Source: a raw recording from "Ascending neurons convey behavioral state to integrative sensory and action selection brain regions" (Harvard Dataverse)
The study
A screen of ascending neurons, which run from the fly's ventral nerve cord to the brain. Their axons were imaged in the neck connective by two-photon microscopy while tethered adult female Drosophila behaved on a ball, spontaneously or after CO2 puffs.

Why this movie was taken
One representative video was made per driver line, for 50 lines; each labels different neurons, and they are not controls for each other. Here SS40134 split-Gal4 drives OpGCaMP6f (cyan, calcium) and tdTomato (red, activity-independent); overlap looks whitish. Top: side camera, fly facing right, scale unknown. Bottom: simultaneous cross-section of the connective, about 0.13 µm/pixel horizontally, vertical scale unknown. White outlines and magenta numbers (0, 1) are drawn axon ROIs and can hide signal. It runs 0-9.97 s at 30 frames/s; the two-photon image updates about 4.3 times/s and is held between. No CO2 puff is recorded. The excerpt (seconds 98-108 of a 150 s composite) was picked automatically, cropped, shrunk and compressed. Speckle is noise and may mask small changes; black margins are probably padding or motion correction, but both bottom corners are blacked-out labels. The panel is not dF/F.

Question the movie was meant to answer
What does the fly do, and does the fluorescence in the marked axons vary with its behavior?

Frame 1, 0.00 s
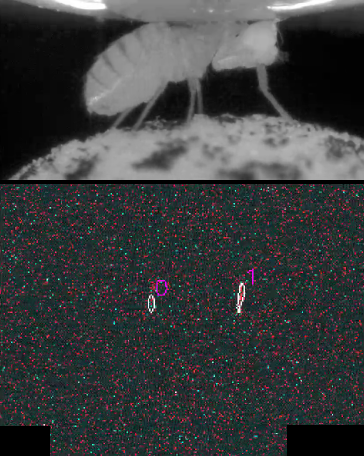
The tethered fly stands on a ball that turns under its legs, so its ventral nerve cord can run the leg motor circuits much as in free behavior while its neck is imaged. Ascending neurons have their cell bodies and dendrites in that cord and send axons through the neck connective to the brain, where they can report what the body is doing, such as walking, resting or grooming. SS40134 labels a small set of them, and the two outlined profiles, one on either side of the connective, are probably a left-right pair cut in cross-section. When such an axon fires, calcium enters through voltage-gated channels and OpGCaMP6f brightens within a fraction of a second, then fades more slowly; tdTomato should stay steady, revealing movement of the tissue. The experiment asks whether calcium in these axons follows particular actions.

At this moment the fly has its visible legs on the ball, with a foreleg reaching forward and the hind legs angled back, a stance that fits either standing or an instant within a step. ROI 1 holds some tdTomato, but neither axon shows OpGCaMP6f clearly above the speckle. Calcium is therefore probably low, though weak activity could be hidden by noise and the drawn outlines.

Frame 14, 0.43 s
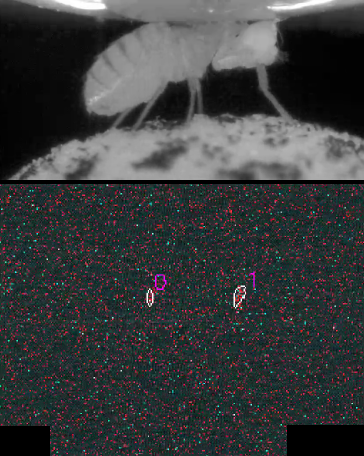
The fly is standing still, which settles the earlier uncertainty between a stance and an instant within a step. Its visible feet keep the same footholds and the ball's surface pattern does not turn for 0.43 s, whereas a walking fly usually completes several steps in that time. Holding this posture is still active work: in other studies, tonic motor neuron firing and feedback from leg proprioceptors keep the joints stiff, and that probably applies here.

Neither ascending axon shows a rise in OpGCaMP6f above the speckle across the two new connective images, so quiet standing comes with no detectable calcium increase. tdTomato still marks ROI 1, and a little appears in ROI 0, so the axons are probably still in view. The outlines shift and change shape, more likely from slight tissue movement and noisy tracing than from any change in the axons. Without movement to compare, this is only a resting baseline.

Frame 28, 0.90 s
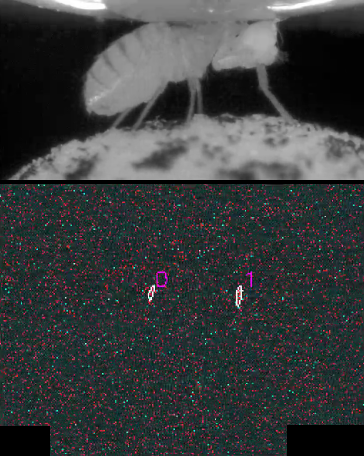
The fly is still standing quietly: its visible feet keep their footholds and the ball does not turn, so the leg circuits are holding a posture rather than producing steps. Neither ascending axon shows a rise in OpGCaMP6f in the two new connective images, which extends the resting baseline to nearly a second. These neurons could be silent at rest, or they could fire at a low, steady rate whose calcium stays below the noise.

In ROI 1, tdTomato looks denser for one connective image and then sparser in the next. Because tdTomato does not report calcium, and OpGCaMP6f does not rise with it, this is more likely photon noise or a slight shift of the axon through the imaging plane than a change in firing. It does support ROI 1 containing a labelled axon that remains in view, so the lack of a calcium rise there is probably not due to losing the axon. ROI 0 is too faint for the same confidence.

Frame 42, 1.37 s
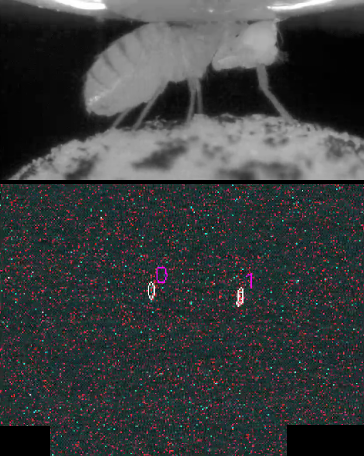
The fly keeps standing, with no step, grooming movement or visible abdominal bending: its legs hold the same footholds and the ball stays still. Its ventral nerve cord is therefore still maintaining posture, and neither ascending axon shows an OpGCaMP6f rise above the speckle in the two new connective images. The resting baseline now spans about 1.4 s.

A strong burst between images would probably not be missed entirely, because GCaMP6f signals in other neurons usually take a few hundred milliseconds to fade, similar to the gap between images here. Isolated spikes or weak tonic firing could still go undetected. tdTomato persists in ROI 1, but ROI 0 looks nearly empty in the latest image. Since tdTomato does not follow activity, this probably reflects few photons or slight displacement of a thin axon, so the absence of a calcium rise is less certain on that side.

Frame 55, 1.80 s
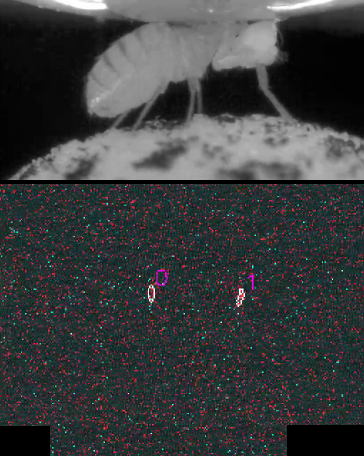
The fly keeps standing, but its abdomen now probably makes a very small movement: the rear end draws slightly forward and downward and stays there, while the legs keep their footholds and the ball remains still. Abdominal muscles, driven by motor neurons at the rear of the ventral nerve cord, could produce this by gently shortening or bending the abdomen, without recruiting the stepping circuits. A breathing-related contraction or passive settling would look similar at this size.

The ascending axons show no clear OpGCaMP6f rise in the one new connective image, so any activity tied to this movement is below detection or falls outside that single sample. tdTomato is visible again inside ROI 0 and persists in ROI 1. That return supports the earlier reading that the left profile was only faint or slightly displaced rather than lost, and makes the absence of a visible calcium rise there somewhat more believable.

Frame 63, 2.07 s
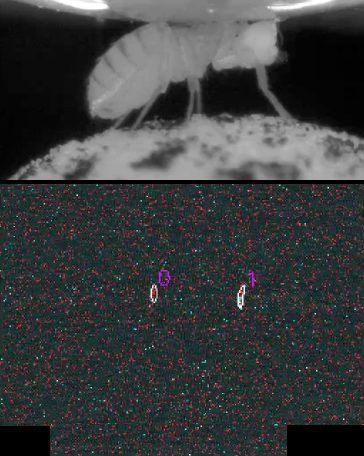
The fly is bending or shortening its abdomen a little further while its legs keep standing. The abdominal tip draws slightly forward and down again while the feet hold their footholds and the ball creeps rearward by only about half a percent of body length. This continued movement in the same direction strengthens the earlier reading of a real abdominal movement, although it is very small. Abdominal motor neurons are probably shortening the ventral body-wall muscles while the leg circuits simply hold posture, although a slow pumping or settling movement is still possible.

In the latest connective image, OpGCaMP6f pixels appear inside ROI 1, which held mainly tdTomato in the image before, and they are denser than the speckle elsewhere. This could be the start of a calcium rise in that axon, perhaps linked to the abdominal movement. However, it is a single sample in which tdTomato also drops, and ROI 0 shows only tdTomato without a matching rise. A response would need to persist in the next images to be believable.

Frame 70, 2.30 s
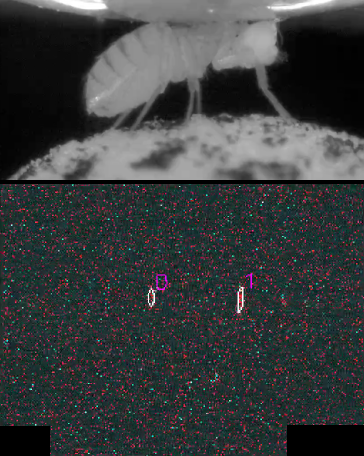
The fly's abdomen is now relaxing or re-extending: over about 0.2 s its tip moves smoothly backward and slightly upward, partly reversing the earlier shortening, while the feet keep their footholds and the ball stays still. The reversal makes one-way passive settling less likely and favours a brief contraction, perhaps one cycle of abdominal pumping, which in insects helps move haemolymph and air. The abdominal muscles probably release while body-wall elasticity and internal pressure lengthen the abdomen again, though active extension could look the same. One incomplete cycle cannot establish a rhythm.

In the one new connective image, the OpGCaMP6f pixels in ROI 1 are gone while tdTomato is strong again, so the possible calcium rise did not persist. A fall to baseline within one image is faster than GCaMP6f usually fades, so noise or a brief displacement of the axon is more likely than firing. ROI 0 shows no rise either. Neither ascending axon therefore shows a lasting response to this small abdominal movement.

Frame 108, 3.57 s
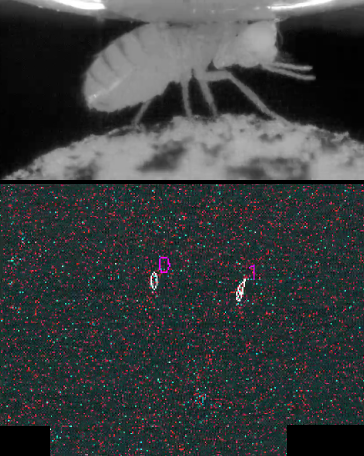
The fly leaves quiet standing and starts to walk. From about 2.7 s the ball creeps rearward by roughly 1% of body length with the feet still on their footholds; from 3.0 to 3.4 s it rolls rearward steadily while one foreleg at a time swings ahead and the middle and hind legs step, so the leg circuits are driving forward walking. From about 3.4 s the ball reverses and rolls toward the head, nearly back to its earlier position by 3.57 s. In similar preparations such anterior ball rotation marks brief backward walking [PMC6197219], though a turn could contribute here. At 3.53 to 3.57 s both forelegs are off the ball, held ahead of the head, while a middle leg reaches far forward, so the middle and hind legs are carrying the body. No rubbing is seen, which makes a foreleg reach during the reversal more likely than grooming.

As movement begins, the axon profiles shift together from image to image, probably because the neck tissue moves with the body. Neither shows a convincing OpGCaMP6f rise in this first half second; ROI 1 is only slightly brighter in the latest image. Any response at movement onset is therefore weak, delayed or hidden by motion.

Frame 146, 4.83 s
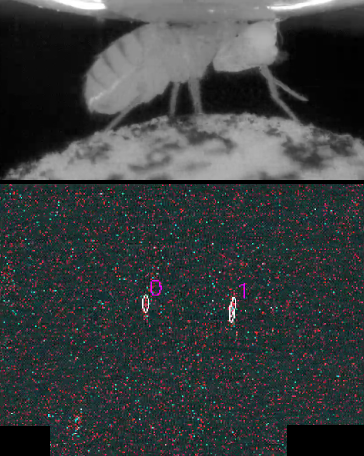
The fly walks forward in bursts with short pauses. After the reversal ends at about 3.65 s, the ball rolls rearward at about 3.7 to 3.9, 4.15 to 4.4 and 4.6 to 4.83 s and barely moves between. Both forelegs are back on the ball by 3.77 s, then one repeatedly lifts and reaches ahead (4.00, 4.20 and 4.83 s) while the middle and hind legs step. With no rubbing visible, this is stepping rather than grooming. During the pause at 4.09 s a leg, probably a hind leg, is flung out behind the abdomen for a single frame, a quick kick or wide swing. Leg circuits in the ventral nerve cord are probably alternating swing and stance, with load and joint feedback helping to time each step.

The two axons shift together with the tissue. ROI 1 now shows more OpGCaMP6f in three successive images from 4.15 to 4.62 s, about two to four times its early resting signal above background, while tdTomato does not rise. This fits calcium entering that axon about a second into walking; earlier images at 3.2 to 3.9 s shifted just as strongly without the rise, so displacement alone explains it poorly. ROI 0 shows no clear match. A bright two-channel spot ventral to the pair at 4.39 s lies where a fainter cluster appeared at 2.76 s relative to the axons, so it is probably fixed in the tissue.

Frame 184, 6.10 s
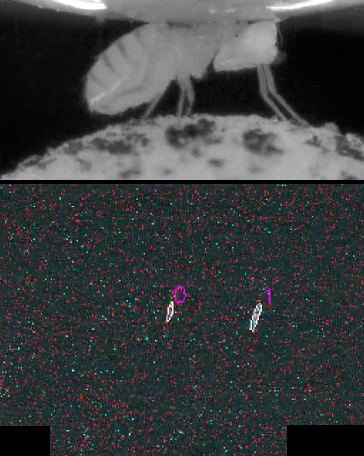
The fly walks more vigorously and changes direction. The ball rolls toward the head at about 4.9 to 5.15 s and again, further, at about 5.27 to 5.52 s, so the fly briefly walks backward or turns. It then reverses into the longest forward burst of the excerpt, from about 5.55 to 6.0 s, pauses for a few frames and begins another by 6.10 s. Both forelegs are off the ball at 5.65 s, one stretched ahead, and at 5.69 s a leg, probably a hind leg, swings out behind the abdomen, as at 4.09 s. Since forelegs usually alternate in walking, this is probably a reach as the leg circuits switch direction, with the other legs carrying the body.

The two axons move by similar amounts and keep their spacing, as expected if the neck tissue shifts as a unit. OpGCaMP6f stays high in ROI 1 in five of the six new images, about three to four times its early resting signal above background, while tdTomato mostly falls. The exception, at 5.32 s, drops to rest level for one image, faster than calcium indicators usually clear, so the axon was probably displaced or poorly sampled. A ratio change of this kind is hard to get from movement alone and favours a walking-related calcium rise in this axon, whether driven by stepping, by changes of direction or by arousal. ROI 0 shows at most a slight change.

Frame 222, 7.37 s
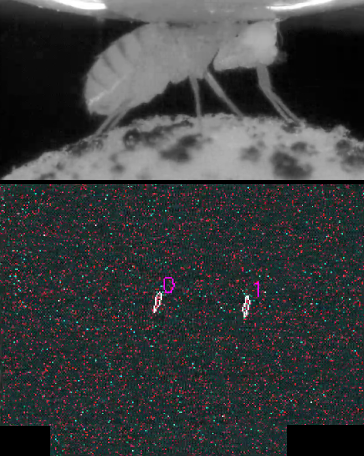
The fly has stopped walking and returned to quiet standing. By 6.30 s the step under way at 6.10 s has ended with the hind legs stretched far back, the middle legs spread and both forelegs planted ahead. The ball and the feet then rock slightly forward together and partly back by 6.74 s, after which the footholds and ball surface hold still. Because the feet move with the ball, this is probably the body's momentum and leg stiffness damping out rather than another step. The leg circuits have probably switched from alternating swing and stance to tonic bracing, again supported by proprioceptive feedback.

OpGCaMP6f in ROI 1 remains raised in all five new images but lower than during walking, about two and a half to three times its early resting signal above background, while tdTomato recovers. A slow decline after the legs stop is what a fading calcium signal should do: the indicator clears over hundreds of milliseconds, and the axon may also keep firing for a while. It strengthens the reading of a walking-related rise in this axon. ROI 0 shows no clear change, and tdTomato indicates that both axons remain in view.

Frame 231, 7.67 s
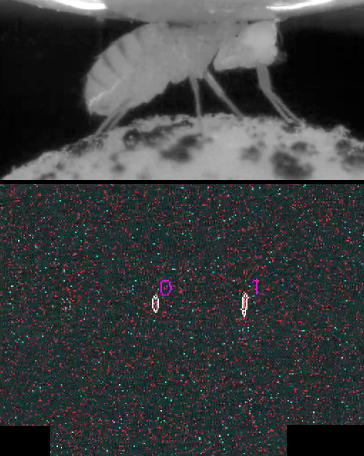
The fly keeps standing with the same footholds on an unmoving ball, so its leg circuits are still holding the braced posture reached after walking. OpGCaMP6f in ROI 1 falls close to its early resting level in the two new connective images while tdTomato there is strong. The raised calcium signal of walking has therefore largely faded within about 1.5 s of the stop, with the axon clearly in view. ROI 0 looks nearly empty and then regains a little tdTomato, as it did during the earlier rest, and shows no rise.

Outside the outlines, a small cluster with mostly OpGCaMP6f-channel signal and a little in the tdTomato channel appears in one connective image and is gone in the next. It lies ventral to the pair and nearer ROI 1, at the same place relative to the axons as the clusters at 2.76 and 4.39 s. Something drifting in haemolymph should not return to one spot, so a dim unmarked profile fixed in the tissue, such as another labelled process or an autofluorescent structure, is more likely to be entering and leaving the imaging plane.

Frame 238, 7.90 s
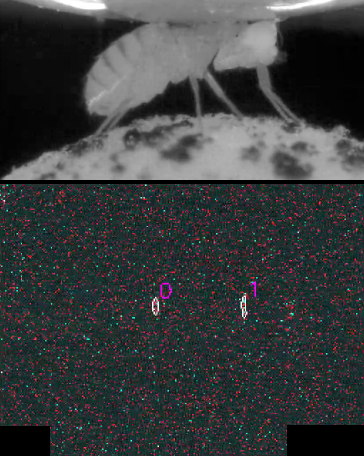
The fly is still standing quietly: its feet keep their footholds and the ball does not turn, so the leg circuits go on bracing the body with no sign of another step. In the one new connective image, ROI 1 shows more OpGCaMP6f than in the two images before, while its tdTomato thins to a few pixels; ROI 0 keeps a little tdTomato without a rise. With the body still, this could be a brief return of firing after walking. But thinning of the activity-independent marker means the axon was poorly sampled or slightly displaced in the same image, so a single sample does not establish activity.

A small loose cluster with signal in both channels appears lateral to ROI 1, where the previous image showed none but where a faint two-channel cluster lay during walking at 4.85 s. That repeat weakly favours an unmarked process shifting into view over a passing particle or noise.

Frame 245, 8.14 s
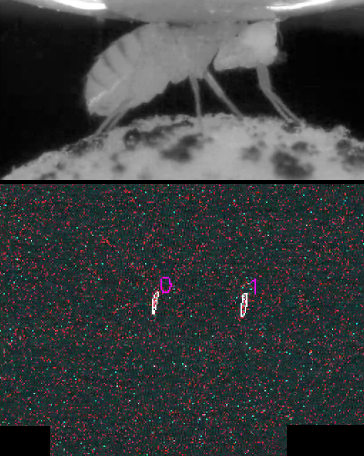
The fly goes on standing with unchanged footholds and an unmoving ball, so its leg circuits are still bracing the body; the pause after walking has now lasted more than a second since the last rocking. In the one new connective image, tdTomato fills more of ROI 1 again and remains in ROI 0, while OpGCaMP6f in ROI 1 drops back to slightly above its early resting level and ROI 0 shows no rise. The brighter OpGCaMP6f at 7.90 s therefore did not persist once the axon was well sampled, which makes renewed firing less likely, though a small remainder of the walking-related signal could still be fading.

The loose two-channel cluster lateral to ROI 1 is gone after a single image. A dim process drifting out of the imaging plane or noise would both look like this, so its identity is still open.

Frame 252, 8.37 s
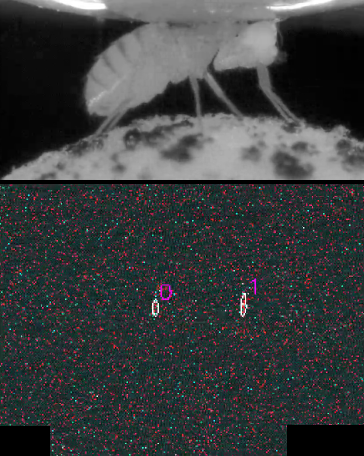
The fly is still standing quietly, with the same footholds on an unmoving ball, so its leg circuits continue their tonic bracing without visible change. Neither ascending axon shows a convincing OpGCaMP6f rise in the one new connective image. A few OpGCaMP6f pixels lie just dorsal to ROI 0 and at the edge of ROI 1, but they are as sparse as the surrounding speckle and partly lie where the drawn outlines changed, so they do not establish activity.

tdTomato persists in ROI 1 and remains weak in ROI 0, whose outline now covers a shorter profile. An axon would not be expected to shrink this much in a quarter of a second while the body is still, so noisy tracing of a dim process, or a slight shift through the imaging plane, is more likely. The resting comparison therefore remains better supported for ROI 1 than for ROI 0.

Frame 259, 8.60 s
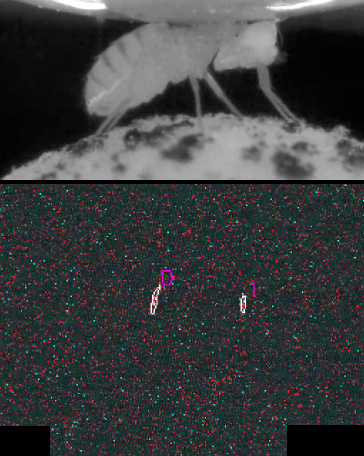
The fly is still standing quietly with the same footholds on an unmoving ball, so its leg circuits continue bracing and no new motor program has begun. In the one new connective image, neither ascending axon shows an OpGCaMP6f rise. The few OpGCaMP6f pixels dorsal to ROI 0 and at the edge of ROI 1 did not persist, which supports reading them as noise rather than the start of a calcium transient.

A little tdTomato remains inside both outlines, so both axons are probably still in view. The ROI 0 outline has lengthened again while ROI 1's has shortened. Simple sideways or up-down movement of the neck would carry both profiles together without changing their lengths in opposite directions, so noisy tracing of dim axons is the likelier cause, although a slight tilt through the imaging plane remains possible. Weak firing could still be hidden on either side.

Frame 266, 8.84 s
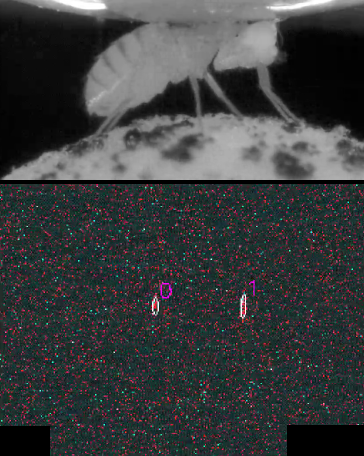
The fly is still standing quietly, with its legs keeping the same footholds on an unmoving ball, so its ventral nerve cord continues to brace the body without starting a new action. In the one new connective image, tdTomato fills both outlined axons more solidly, including the usually faint ROI 0, while OpGCaMP6f rises in neither. With the activity-independent marker this clear on both sides, loss of the axons from view is an unlikely reason for the missing calcium signal, and the resting comparison for ROI 0 is better supported than in the last few images. Low-rate firing below the noise remains possible.

The outlines have again changed length in opposite directions, ROI 0 shortening and ROI 1 lengthening, the reverse of the previous change. Such back-and-forth in a motionless fly fits noisy tracing of dim axons better than a progressive tilt of the neck tissue.

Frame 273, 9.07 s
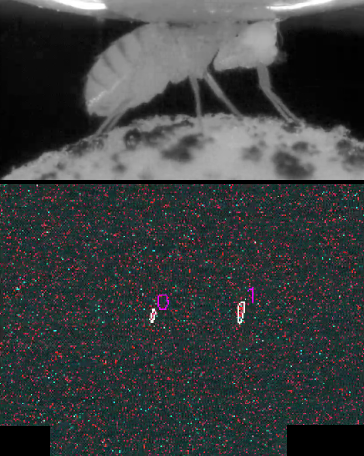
The fly keeps bracing on the same footholds over an unmoving ball, but the tissue in its neck probably shifts slightly. In the one new connective image, both axon profiles lie further ventral and about 0.3 micrometre to the same side, with their sideways spacing nearly kept. Noisy tracing alone would not readily move both together, so this differs from the earlier opposite changes in outline length. A similar joint ventral shift and return occurred at 7.4 to 7.6 s, also with the body still. With legs and abdomen quiet, a small internal movement is a reasonable guess, such as neck muscle tension, gut movement or a haemolymph pulse, though a scanning or registration offset could look the same.

tdTomato moves with both outlines, so the axons remain in view, although ROI 0 is again traced as a shorter profile. OpGCaMP6f shows only a pixel or so at the ventral end of ROI 1, no more than the speckle, so neither axon shows a detectable calcium rise with this shift.

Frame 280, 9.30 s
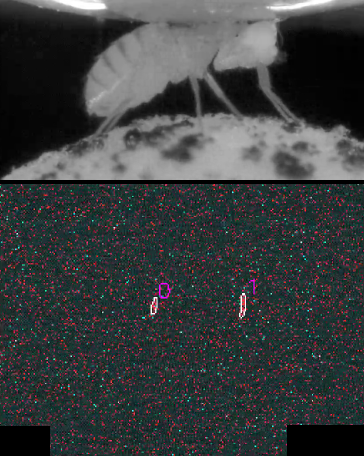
The neck tissue moves back dorsally while the fly stays braced, so the ventral displacement at 9.07 s was brief rather than a lasting change in neck position. In the one new connective image, both axon profiles lie further dorsal with their sideways spacing almost unchanged, yet the legs, abdomen and ball remain still. Elastic recoil after a small neck muscle contraction, gut movement or haemolymph pulse could do this. A scanning or registration offset fits equally well, and two such excursions, at about 7.4 and 9.1 s, cannot establish a rhythm.

tdTomato travels with both profiles and is clear in ROI 1, so the axons are still in view. OpGCaMP6f rises in neither: the pixel or so at the ventral end of ROI 1 is gone, and the few just outside ROI 0 are no denser than the speckle. Neither axon therefore shows a detectable calcium response to the displacement or its return, though weak firing could still be hidden.

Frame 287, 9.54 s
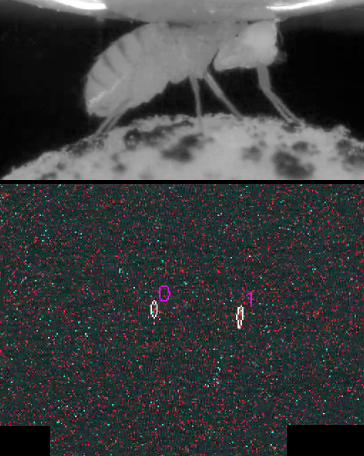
The fly keeps bracing on unchanged footholds while its neck tissue may shift ventrally again. In the one new connective image, ROI 1 drops clearly and moves slightly toward ROI 0, whereas ROI 0 drops only a little. A rigid sideways or up-down shift would move both axons equally, so slight twisting of the connective, tissue deformation during the scan or noisy tracing is more likely. This weakly supports recurring internal motion, but the unequal movement and still body leave its cause open and show no rhythm.

tdTomato remains in ROI 1 but is thin in ROI 0, where a pixel or two of OpGCaMP6f appears. That is no more than the speckle and unmatched in ROI 1, so neither axon shows a convincing calcium rise. A loose, mostly OpGCaMP6f-channel cluster also appears ventral to the pair and closer to ROI 1, at the same place relative to the axons as the clusters at 2.76, 4.39 and 7.41 s. This repeat favours a dim unmarked profile fixed in the connective or nearby tissue, seen only when it lies in the imaging plane, over a passing particle or noise.

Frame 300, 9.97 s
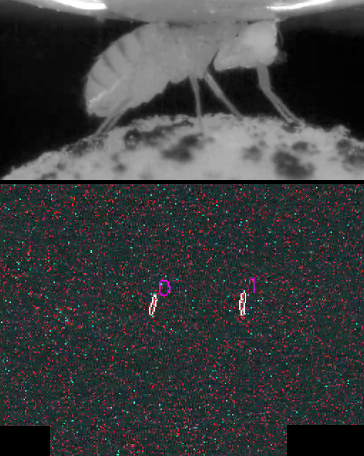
The fly ends the excerpt still bracing on the same footholds over an unmoving ball, while the neck tissue probably recoils dorsally once more. In the one new connective image, ROI 1 rises well and moves back away from ROI 0, which rises less, so the pair is almost level again. This undoes the unequal displacement at 9.54 s, as elastic tissue might, but noisy tracing or distortion during the scan could do the same.

tdTomato is clear in both axons, so both remain in view. OpGCaMP6f shows only a few pixels, at the dorsal tip of ROI 0 and beside ROI 1, so both are at their early resting level. The loose ventral cluster is no longer distinct, but its repeated return to one place relative to the axons still favours a dim unmarked profile over something passing by.

Across standing, stepping and standing again, ROI 1 carries the only believable calcium change: OpGCaMP6f rises from about 4.15 s, after about a second of walking, stays mostly high while the fly steps, and fades over one to two seconds after it stops. ROI 0 shows no clear match. One bout cannot separate stepping from direction changes or arousal, and actions not performed remain untested.

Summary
Ascending neurons carry information about body state from the ventral nerve cord to the brain. If the two outlined SS40134 axons fired strongly, calcium entry should brighten OpGCaMP6f while tdTomato stayed steady. The fly first stood still, its leg circuits bracing the body on fixed footholds (0 to about 3.0 s). Within this rest, its abdomen shortened or bent very slightly from about 1.5 s, peaked near 2.0 s and slowly re-extended until about 2.8 s. It walked from 3.0 to about 6.3 s in bursts, mostly forward, with reversals toward backward walking or turning at about 3.4 to 3.65, 4.9 to 5.15 and 5.27 to 5.52 s. The fly stopped by 6.30 s, rocked with the ball until about 6.74 s, and stood in a new, more spread stance until 9.97 s. tdTomato kept the axons mostly identifiable, though ROI 0 was often faint. OpGCaMP6f in ROI 1 rose from about 4.15 s, averaged about three times its early resting signal above background while the fly walked, and returned close to rest by about 8.6 s. ROI 0 showed no clear match.

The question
The movie answers the question partly. The behaviour is clear: the fly stands, walks forward with three brief reversals (3.0 to about 6.3 s), then stands again. ROI 1's fluorescence varies with it. OpGCaMP6f is low at rest (0 to 1.7 s), high in most images from 4.15 to 6.25 s, lower but still raised at 6.5 to 7.2 s, and near rest after 8.5 s. tdTomato does not rise with it, and strong tissue shifts at 3.2 to 3.9 s came without the increase, so movement alone explains it poorly. A walking-related calcium rise in this axon is therefore likely, about a second after onset. The limits are real: the outlined profile is only a few pixels wide, single resting images also brighten (2.07, 2.76 and 7.90 s), one walking image (5.32 s) is low, and the panel is not dF/F. One bout in one fly cannot separate stepping from direction, posture or arousal. In ROI 0 weak activity cannot be excluded.

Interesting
First, the rise appears in ROI 1 and not clearly in ROI 0, and it lags walking onset. The pair could differ in firing, for example with turning, or the fainter axon could simply be below detection. I am fairly confident of the rise in ROI 1 but not of the asymmetry. Raw dF/F from many bouts, sorted by turn direction and walking direction, could test it.

Second, the abdomen shortened and re-extended while the legs held still (about 1.5 to 2.8 s). This could be one pumping cycle or a postural movement. The movement is very small but smooth; its cause is unknown. Abdomen tracking over longer rests, with respiratory gas recording, could test for a rhythm.

Third, a loose cluster ventral to the pair returned to the same place relative to the axons (2.76, 4.39, 7.41 and 9.54 s), even as the tissue moved. It is probably a dim unmarked process or autofluorescent structure fixed in the tissue and only sometimes in the imaging plane. Small joint shifts of both axons while the body was still (7.4 and 9.1 s) show that the plane does wander, though scanning offsets fit too. Volumetric imaging, and flies without reporters, could identify it.

